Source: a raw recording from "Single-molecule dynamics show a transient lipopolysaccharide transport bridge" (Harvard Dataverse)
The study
The authors film single dye-labelled Lpt subunits (LptA, B, C, D or E), proteins that carry LPS from the inner to the outer membrane, in live bacteria (inferred to be Escherichia coli), and test how altered Lpt proteins or LpxC inhibition affect their behaviour.

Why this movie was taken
It is one of several recordings of labelled LptB, the cytoplasmic ATPase of the inner-membrane complex, in cells induced with arabinose (concentration unknown) to make an LptC-LptA fusion; uninduced cells are the control. Yellow to white: LptB by TIRF, which lights only the cell side next to the coverslip; the subunit is inferred from strain numbers. Blue: cell bodies from one phase-contrast still taken about 22 s earlier and repeated in every frame, so it cannot show change and may be offset. 150 frames, 0.10 s apart, 0 to 15.2 s of a 41 s recording; no stimulus during filming. Spot-rich 30.7 µm crop, 0.080 µm per pixel, lightly smoothed, background subtracted, fixed contrast, no bleach or drift correction. Spots can vanish by bleaching, blinking or leaving the lit zone; some may be dye on the glass.

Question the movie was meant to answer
How do single LptB spots move or stay in place when the LptC-LptA fusion is induced, compared with uninduced cells?

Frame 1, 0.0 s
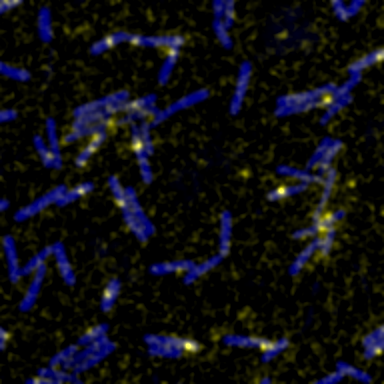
These rod-shaped bacteria, inferred to be *E. coli*, are building an outer membrane whose outer leaflet is LPS made at the inner membrane. From other work, an LptB dimer on the cytoplasmic face hydrolyses ATP to drive LptF and LptG, which lift LPS out of the inner membrane and pass it to LptC. LptA then forms a periplasmic bridge from LptC to LptD and LptE in the outer membrane. LptB therefore reports the state of the whole machine: in a free inner-membrane complex it should diffuse, whereas a completed bridge should tether it to the nearly immobile outer membrane. The induced LptC-LptA fusion probes how linking these two bridge parts alters that balance, though one frame cannot reveal motion.

At the start, labelled LptB is sparse: many cells carry one or a few compact spots and others none, so most of the machines are probably unlabelled, dark or outside the lit zone. One bright spot sits near the end of a rod, and two lie close together where several cells meet, so their host cells are uncertain. Brightness alone does not tell one molecule from several. Two fainter spots lie clear of any cell and are probably dye on the glass, a useful reference for immobility.

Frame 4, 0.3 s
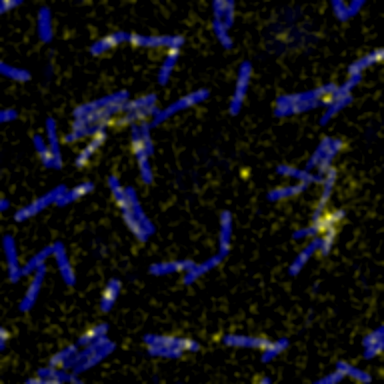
Several LptB molecules hold their positions over these 0.3 s, as expected if their inner-membrane complexes are slowed or anchored, possibly by a completed bridge to the outer membrane. The close pair where several cells meet, the spot in the short isolated rod and others elsewhere stay put to within the blur of a spot. A freely diffusing membrane complex could plausibly move a few tenths of a micrometre in this time, but slow diffusion would look the same over so short an interval, and dye on the glass beneath a cell is not excluded.

The bright LptB near one rod's end dims in place over successive frames and is gone by 0.3 s, with no clear displaced spot nearby. Bleaching, blinking or movement out of the lit zone could explain that; it is not evidence of bridge disassembly. Of the cell-free spots, one fades close to background, while the other, and a fainter one between two rods, brighten in place. Dye fixed on glass therefore changes brightness without moving, and LptB brightness alone cannot report LptB motion either.

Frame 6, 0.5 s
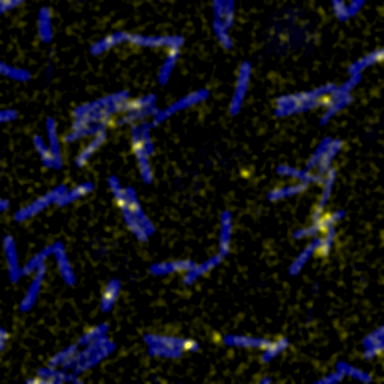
LptB now seems to show two kinds of behaviour side by side: spots that hold position, and signal that spreads or shifts along a cell between frames. Held spots include the one in the short isolated rod and the close pair where several cells meet, consistent with anchored or slow inner-membrane complexes. Just beside that pair, signal smeared along a neighbouring rod at 0.3 and 0.4 s gathers into a compact patch near its end at 0.5 s. One LptB moving during each exposure and then slowing could produce this, but so could several dim molecules with one brightening.

In two rods lying side by side, one spot, already lit at the start, sharpens by 0.4 s and a second stands out about 1 µm away at 0.5 s, probably by slowing, blinking on or entering the lit zone.

The faint cell-free spot between two rods fades and returns in place, a reminder that brightness changes alone do not report LptB motion.

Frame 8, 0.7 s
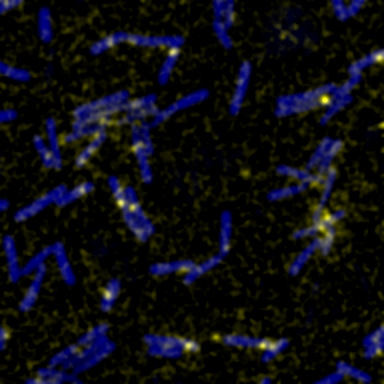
LptB continues in two modes, and the mobile one looks unsettled. Beside the close pair where several cells meet, the signal that had gathered near one rod's end spreads back along the cell by 0.6 s and stays diffuse and weaker at 0.7 s, so any pause there lasted only about a frame. Brief hesitation of an untethered complex would fit, as would flicker among several dim molecules, but a lasting bridge to the outer membrane would not be expected to release so soon.

By contrast, the two spots in the side-by-side rods, about 1 µm apart, hold position through 0.7 s, as does the spot in the short rod, consistent with slow or anchored complexes. The brightest LptB, in the upper-right cell group, shifts about 0.2 µm between 0.4 and 0.7 s, so brightness and compactness do not guarantee a fixed complex. Other spots brighten or dim in place, and so does a cell-free spot, which drops to about half its brightness between 0.6 and 0.7 s. Dye photophysics thus probably explains much of the change, and bridge making or breaking cannot be read from it.

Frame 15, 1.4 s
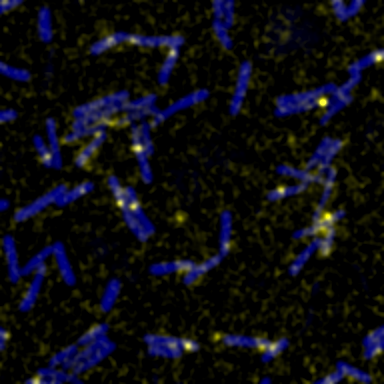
Some LptB spots now hold for over a second, which makes slow or anchored inner-membrane complexes more plausible than the earlier, shorter views could. The two spots in the side-by-side rods stay about 1 µm apart, and the close pair persists despite flicker. Beside that pair, the neighbouring rod's signal remains diffuse, probably mobile LptB or several dim molecules.

The bright LptB near one rod's end, lost at 0.3 s, relights abruptly at 1.1 s within about 0.1 µm of its old place and holds there. One slow complex whose dye blinked explains this best, though a second molecule at the same site is possible. LptB in the short rod stays put through 1.3 s, then vanishes in a single frame; that fits bleaching or blinking of one dye, though departure is possible. A cell-free spot also comes and goes in place, showing that such appearances need no machine assembly.

The brightest LptB shifts a further 0.2 µm or so, ending about 0.4 µm from its start. That is several times the scatter of the side-by-side spots, so it probably reflects slow movement, or one dye fading as a close neighbour brightens.

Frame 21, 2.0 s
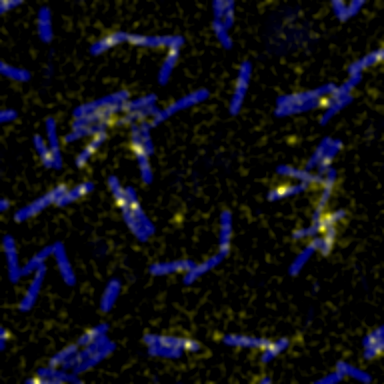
Most of the held LptB stays put for another 0.6 s while its brightness changes, so slow or anchored inner-membrane complexes remain the best reading for this subset. The two spots in the side-by-side rods keep their spacing, and the close pair stays in place even as the brighter partner switches around 1.8 s. The LptB that relit near one rod's end brightens in place by 2.0 s. A dye recovering, a second labelled subunit in the same LptB dimer or a shift toward the coverslip could each explain this, so it need not mean new recruitment.

Elsewhere, LptB signal redistributes along one rod between frames, and near another cell's end it alternates between two spots and a single patch, fitting mobile complexes or several flickering dyes.

The brightest LptB, after shifting about 0.4 µm in its first 1.3 s, now stays within about 0.1 µm. One complex that moved slowly and then settled would fit, as would a second, steadier dye taking over nearby; neither shows capture by a bridge.

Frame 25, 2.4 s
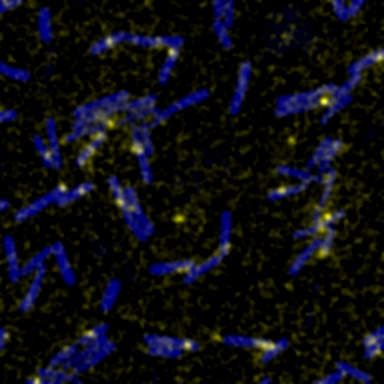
LptB held in place still outlasts its own brightness changes, which favours slow or anchored inner-membrane complexes with blinking dyes over bridges repeatedly forming and breaking. The LptB near one rod's end, brightest at 2.0 s, dips slightly at 2.1 to 2.2 s, recovers by 2.3 s and is weaker at 2.4 s, all at one site. That flicker makes lasting recruitment of a second labelled subunit less likely. The side-by-side rods' LptB spots also fade by 2.4 s without clear displacement, and one partner of the close pair weakens sharply at 2.4 s. A cell-free spot dims at 2.3 s and returns in place.

Beside the close pair, the neighbouring rod's LptB signal stays spread along the cell through 2.3 s, then gathers near its end at 2.4 s, as it did briefly at 0.5 s. A mobile complex confined by the cell end could revisit this site, but one of several dim dyes brightening there would look similar. One frame cannot show capture by a bridge.

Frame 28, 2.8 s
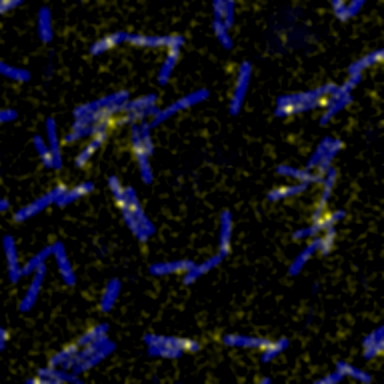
The LptB spots in the side-by-side rods return at their former sites after fading, bright by 2.6 s and still about 1 µm apart at 2.8 s. That fits slow or anchored complexes whose dyes blink, since an untethered complex would probably have wandered off during the dim phase.

At the close pair, one LptB partner keeps its place while the other, which weakened at 2.4 s, is no longer seen at its site. The spot that stands out at 2.7 to 2.8 s is a different one, only about 0.6 µm from the surviving partner instead of about 1 µm, where a dimmer spot had shown before. Bleaching of one dye and brightening of a third would explain this; a move between the two sites cannot be excluded. In the neighbouring rod, LptB signal gathered at the cell end at 2.4 s has spread back along the cell by 2.6 s, which argues against capture by a lasting bridge.

In the cell group holding the brightest LptB, another spot emerges almost 3 µm away at 2.7 s and strengthens there. Slowing, blinking on or entry into the lit zone could explain it. Cell-free dye also appears and fades, so this is not evidence of recruitment.

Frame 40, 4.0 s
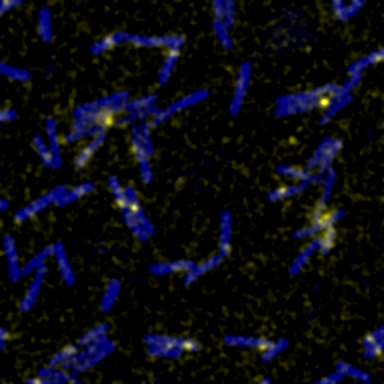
LptB at the brightest site, in the upper-right cell group, stays within about 0.1 µm through 4.0 s. Since its early shift ended near 1.3 s it has held for almost three seconds, which strengthens the case for an anchored or very slow inner-membrane complex, unless this is dye on the glass beneath the cell.

The LptB spot that emerged almost 3 µm away in that group persists to 3.0 s, is gone by 3.2 s and has not returned by 4.0 s. Bleaching, a long dark state, departure or renewed diffusion could explain so brief a visit, which gives no sign of lasting capture by a bridge.

In the large upper-left group, LptB gathers into a bright compact spot around 3.0 s that lasts, with flicker, for about a second. The side-by-side rods' LptB spots keep alternating in brightness at the same spacing, consistent with blinking on slow complexes. At the close pair's site the surviving partner stays put while dimmer signal beside it comes and goes. The neighbouring rod's LptB gathers near its end at 3.9 s and is spread out again at 4.0 s, a third one-frame visit that fits mobile or several dim molecules. Cell-free dye also switches on and off, so none of these intensity changes reports bridge turnover.

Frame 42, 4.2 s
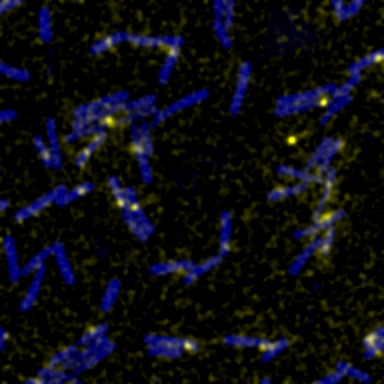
LptB in the side-by-side rods stays at its two sites, about 1 µm apart. One spot brightens at 4.1 s and the two are nearly equal by 4.2 s, as expected for blinking dyes on slow or anchored complexes.

A cell-free spot between two cell groups, faint until 4.0 s, jumps in brightness within two frames and by 4.2 s slightly outshines the brightest LptB, which dims without moving. With no cell beneath it, this is probably dye on the glass, and the abrupt rise fits a dye switching on. Brightness plus immobility therefore does not identify a bridged machine.

Where several cells meet, the surviving partner of the close pair tightens into one patch by 4.2 s, while signal in the neighbouring rod weakens. In the thin rod above, faint signal lies at its near end at 4.0 s and farther along at 4.2 s. A single membrane complex is unlikely to travel roughly 2 µm so quickly; separate flickering molecules or, possibly, unassembled cytoplasmic LptB fit better.

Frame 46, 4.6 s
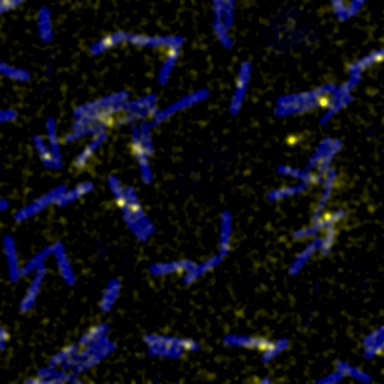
LptB at the close pair's site, where several cells meet, still fits slow or anchored complexes with independently blinking dyes. The merged patch separates into two spots by 4.4 s, about 0.6 µm apart, and only one remains compact at 4.6 s, the partner that has held this place since the start. The other fades without visibly travelling, so bridge disassembly is not implied. In the neighbouring rod, LptB stays spread along the cell, briefly brightening near the pair at 4.4 s, consistent with mobile or several dim molecules.

The side-by-side rods keep both LptB sites through further flicker, and the brightest LptB also holds still. So does the cell-free spot, a reminder that dye on glass looks equally fixed.

In the thin rod above the pair, faint signal disappears and returns near its earlier far-end site at 4.5 s, favouring flicker over transport. A lone rod gains a spot only at 4.6 s, too briefly to call slowing or capture.

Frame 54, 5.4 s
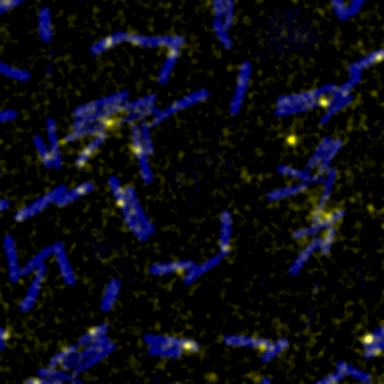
LptB in the cell group near the lower-right edge gives this interval's clearest change: a spot at one cell's margin turns bright between 5.1 and 5.3 s and stays there at 5.4 s. Weak signal lay within about 0.3 µm at 4.7 and 5.1 s, so a dye switching on or a molecule already there moving closer to the coverslip is more likely than long-range arrival. Two frames cannot show capture by a bridge, and dye on the glass is possible.

In the large upper-left cell group, LptB sharpens again into a compact spot by 4.9 s, at about the site lit around 3 s, and is still compact at 5.4 s, which fits slow complexes with blinking dyes or repeated occupancy of one site. The side-by-side rods lose one spot after 5.0 s, fading by 5.3 s with little displacement, while the other stays put. The surviving partner of the close pair weakens and broadens.

The lone rod's spot from 4.6 s disperses by 4.9 s, giving no sign of lasting tethering. The cell-free spot still flickers in place.

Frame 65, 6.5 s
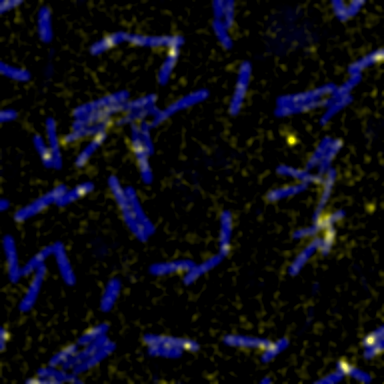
The brightest LptB, in the upper-right cell group, disappears in one frame at 5.5 s and is still absent at 6.5 s. It had held within about 0.1 µm for some four seconds, after its early 0.4 µm shift. Abrupt loss without visible travel best fits bleaching or a long dark state, though departure or release from glass remains possible. If this was cell-bound LptB, its visible lifetime sets only a minimum for how long the complex stayed held. In the side-by-side rods, the spot that had outlasted its partner similarly vanishes between 6.1 and 6.3 s, after more than six seconds in place, leaving both sites dark.

Beside the close pair, the neighbouring rod's LptB signal gathers at 6.1 s, spreads by 6.3 s and gathers again at 6.5 s. This time it gathers on the side facing the pair, more than 1 µm from the far end where it collected before. Mobile LptB or flickering molecules fit better than one lasting capture site.

The cell-margin spot near the lower-right edge holds for over a second, consistent with a slow complex or dye on the glass. LptB where two rods meet nearby appears at 6.3 s and is bright by 6.5 s, too briefly to interpret.

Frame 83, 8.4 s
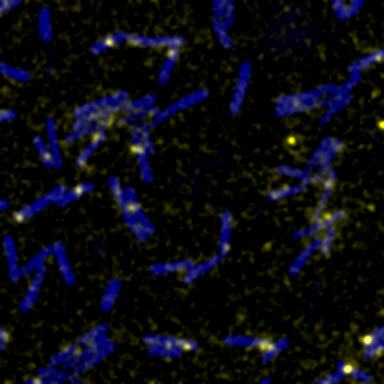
LptB in several cells now stays put for more than a second, consistent with slow or anchored inner-membrane complexes. In the side-by-side rods, the second spot, dark since about 5.3 s, relights at 7.0 s within about 0.1 to 0.2 µm of its old place and holds through 8.4 s; its partner, lost near 6.2 s, stays dark. A slow complex with a blinking dye fits, though another molecule arriving at the same site is possible. LptB at a separate rod's outer end also relights and stays visible.

Where several cells meet, the surviving partner of the close pair remains at its place, brightest at 7.4 to 7.8 s and then dimmer. It has been there since the start, so its seconds-long hold is better established than that of most spots here.

Near the lower-right edge, LptB where two rods meet dims by 7.1 s, returns from 7.3 s and is bright by 7.5 s, displaced about 0.3 µm. The nearby cell-margin spot shifts about 0.2 µm outward. Slow movement or alternating neighbouring dyes could explain both shifts, while the bright cell-free dye stays fixed.

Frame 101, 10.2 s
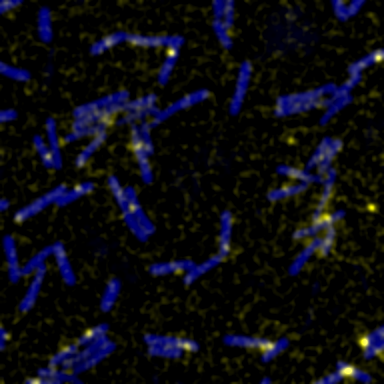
Most held LptB stays put for another 1.8 s, extending the slow or anchored class. In the side-by-side rods, the spot relit since 7.0 s dims but holds its place, now for about three seconds. At the close pair's site, two spots about 0.6 µm apart resolve at 8.7 and 9.9 s; the long-held partner dominates between, fitting unequal blinking of neighbouring complexes.

Near the lower-right edge, the cell-margin LptB first slips about 0.2 µm back inward by 9.0 s, then shifts about 0.4 to 0.5 µm outward by 10.2 s. Cell-free dye and another spot in the same cell group stay within about 0.1 µm. Back-and-forth motion on this scale suggests slow, confined wandering and argues against dye fixed on glass or the whole group shifting. A single cell may still be rocking, since its outline is an earlier still, so this need not be LptB sliding in the membrane.

In the large lower-left group, LptB relights by 9.9 s at a site that was lit on and off until about 6.6 s, and remains at 10.2 s; blinking or reoccupation is more likely than first capture. Cell-free dyes also fade, vanish and brighten, so such switching does not report bridge turnover.

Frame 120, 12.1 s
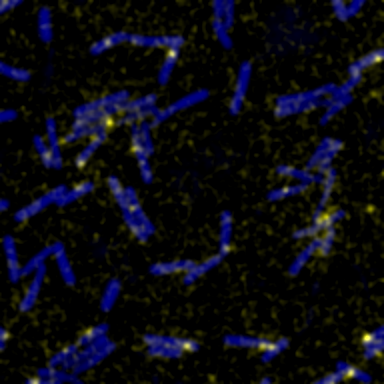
LptB at the cell margin near the lower-right edge reverses its outward shift: it returns about 0.2 µm toward the cell by 11.2 s, then slides about 0.3 µm along the margin by 12.1 s. Slow wandering within a confined area, or rocking of a loosely held cell, fits this; another spot in the same cell group holds still, so the whole group is probably not shifting. Nearby, LptB where two rods meet stays bright to 11.8 s, then fades as its centre shifts about 0.4 µm. Real movement or a dimmer neighbour left behind could give that shift.

In the large upper-left group, LptB becomes compact by 10.8 s, blurs at 11.8 s and returns at the same site by 12.1 s. That suggests blinking or brief local motion around a slow complex, not successive captures. The side-by-side rods still keep their relit LptB spot, now held for about five seconds.

Beside the close pair, signal gathers faintly near the neighbouring rod's far end at 11.2 s and disperses by 11.5 s, again without lasting retention. Cell-free dye also fades and recovers in place.

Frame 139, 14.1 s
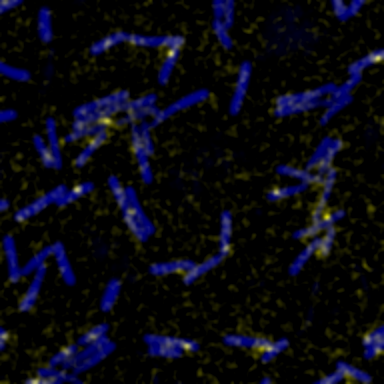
LptB shows its clearest rearrangement of this interval in the rod whose bright end spot blinked in the opening second. A dim spot held there through 12.4 s is indistinct at 12.8 s. By 13.1 s signal lies about 0.7 µm nearer the rod's outer end, where it stays through 14.1 s. One mobile complex that travelled and then slowed would fit, but the gap in the track means a second dye could have switched on instead, and a one-second dwell does not show bridge capture.

Near the lower-right edge, LptB where two rods meet recovers near its place from 12.6 s and falls nearly to background by 13.4 s, so its earlier fading was not final loss. The cell-margin LptB flickers without obvious further wandering and is dim at 14.1 s. At the close pair's site the long-held partner remains compact as fainter signal beside it fades. The side-by-side rods' relit spot goes dark from about 12.9 to 13.4 s and then returns about 0.2 µm away, consistent with blinking on a slow complex, though a neighbour lighting up would look similar. Cell-free dye flickers likewise.

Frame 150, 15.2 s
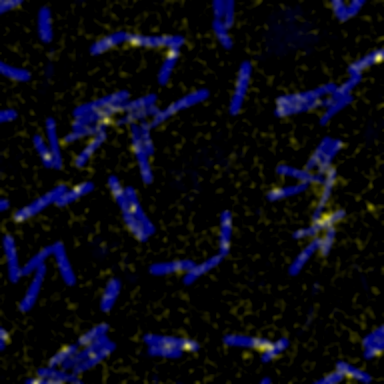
LptB still shows both behaviours at the end of this recording segment. In the rod where it reappeared nearer the outer end, LptB stays near its new site for about two seconds, dimming by 15.0 s, so slow or anchored behaviour is plausible there. The side-by-side rods still show their relit spot, eight seconds after it returned and despite a half-second dark gap near 13 s. LptB where two rods meet near the lower-right edge reappears near its old site around 14.5 to 14.7 s and then weakens; such gaps fit dark dyes on a slow complex. The cell-margin LptB, by contrast, is lost just after 14.1 s, having lasted about nine seconds, and has not returned by 15.2 s.

At the close pair's site, the partner held since the start is still present, within about 0.1 µm of its first position; a second spot resolves briefly near 14.7 s and the signal is a broad patch by 15.2 s. Signal at the neighbouring rod's end spreads by 14.3 s and stays weak. In the upper-right group, LptB gathers at one cell end from 14.7 to 15.0 s, then disperses, again without lasting retention.

Cell-free dye also brightens in place. Whether the fusion changes the held fraction needs tracks from uninduced cells.

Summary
LPS made at the inner membrane must cross to the outer leaflet of the outer membrane. From other work, LptB dimers power LptF and LptG, which pass LPS to LptC and along an LptA bridge to LptD and LptE [PMC9972910]. LptB should therefore diffuse in free complexes and slow when a bridge tethers it. A colicin bridge to outer-membrane proteins similarly slows TolA, another inner-membrane protein [PMC5852019].

Over 15.2 s, sparse LptB showed two apparent behaviours. Held spots included one partner of the close pair, in place within about 0.1 µm for the whole movie; its original partner was lost after 2.4 s. The brightest spot shifted about 0.4 µm by 1.3 s, then held until a one-frame loss at 5.5 s. In the side-by-side rods, about 1 µm apart, one spot lasted from 0 to 6.2 s and never returned; the other, seen from about 0.4 s, went dark near 5.3 s and relit at 7.0 s at its old site, lasting with a short gap to 15.2 s. Spread signal in the rod beside the close pair gathered at its far end only briefly (0.5, 2.4, 3.9 and faintly 11.2 s) and on the side facing the pair at 6.1 and 6.5 s. Much of the change was probably blinking or bleaching, which cell-free dye also showed.

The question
The movie answers this partly. In induced cells, many LptB spots stay put for seconds: compare the side-by-side rods at 1.4 and 4.2 s (both spots) and at 8.4 and 15.2 s (one). Other LptB signal stays spread along cells or shifts, as by about 0.7 µm at 12.4 to 13.1 s in the rod with the early bright end spot, but flickering neighbours could mimic that. Holding fits a bridge, yet slow diffusion, clustering or dye on glass remain possible, as the fixed cell-free spot at 4.2 and 8.4 s warns. Two uninduced recordings also contain spots that stay lit at one site for most of 15 s. In a rough count, the 20 brightest spots recurred within 0.16 µm one second later in 56 to 61% of cases in three induced recordings and 55 to 59% in two uninduced ones. That count mixes cell-bound LptB with glass dye and differs with spot density, so it cannot rule out a fusion effect, but holding as such is not unique to induced cells.

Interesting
1. Several LptB sites near cell ends or where rods meet stay lit in most frames from 0 to 15 s with little overall dimming, including two in the groups along the lower edge, while other spots vanish in one frame. They could be polar or septal machines, LptB aggregates, autofluorescence or overlapping cells. Uninduced cells show similar sites. Confidence in the pattern is moderate, in its meaning low. Test with unlabelled cells, a division marker and isolated cells.

2. LptB signal relights at old sites after dark gaps, as in the side-by-side rods (about 5.3 to 7.0 s) and near one rod's end (0.3 to 1.1 s), each within about 0.1 to 0.2 µm. One slow complex with a blinking dye, or a cluster or site occupied by successive molecules, could explain this. Confidence is moderate for the relighting, low for the cause. Test with single-label calibration, photobleaching steps and two-colour LptB.

3. LptB at a cell margin moved inward, then 0.4 to 0.5 µm outward by 10.2 s, partly back and along the edge by 12.1 s, and was lost after 14.1 s, while cell-free dye and another spot in its cell group stayed within about 0.1 µm. This could be confined wandering or one rocking cell; confidence is moderate for the motion, low for the cause. Test with simultaneous cell imaging and a fixed outer-membrane marker.

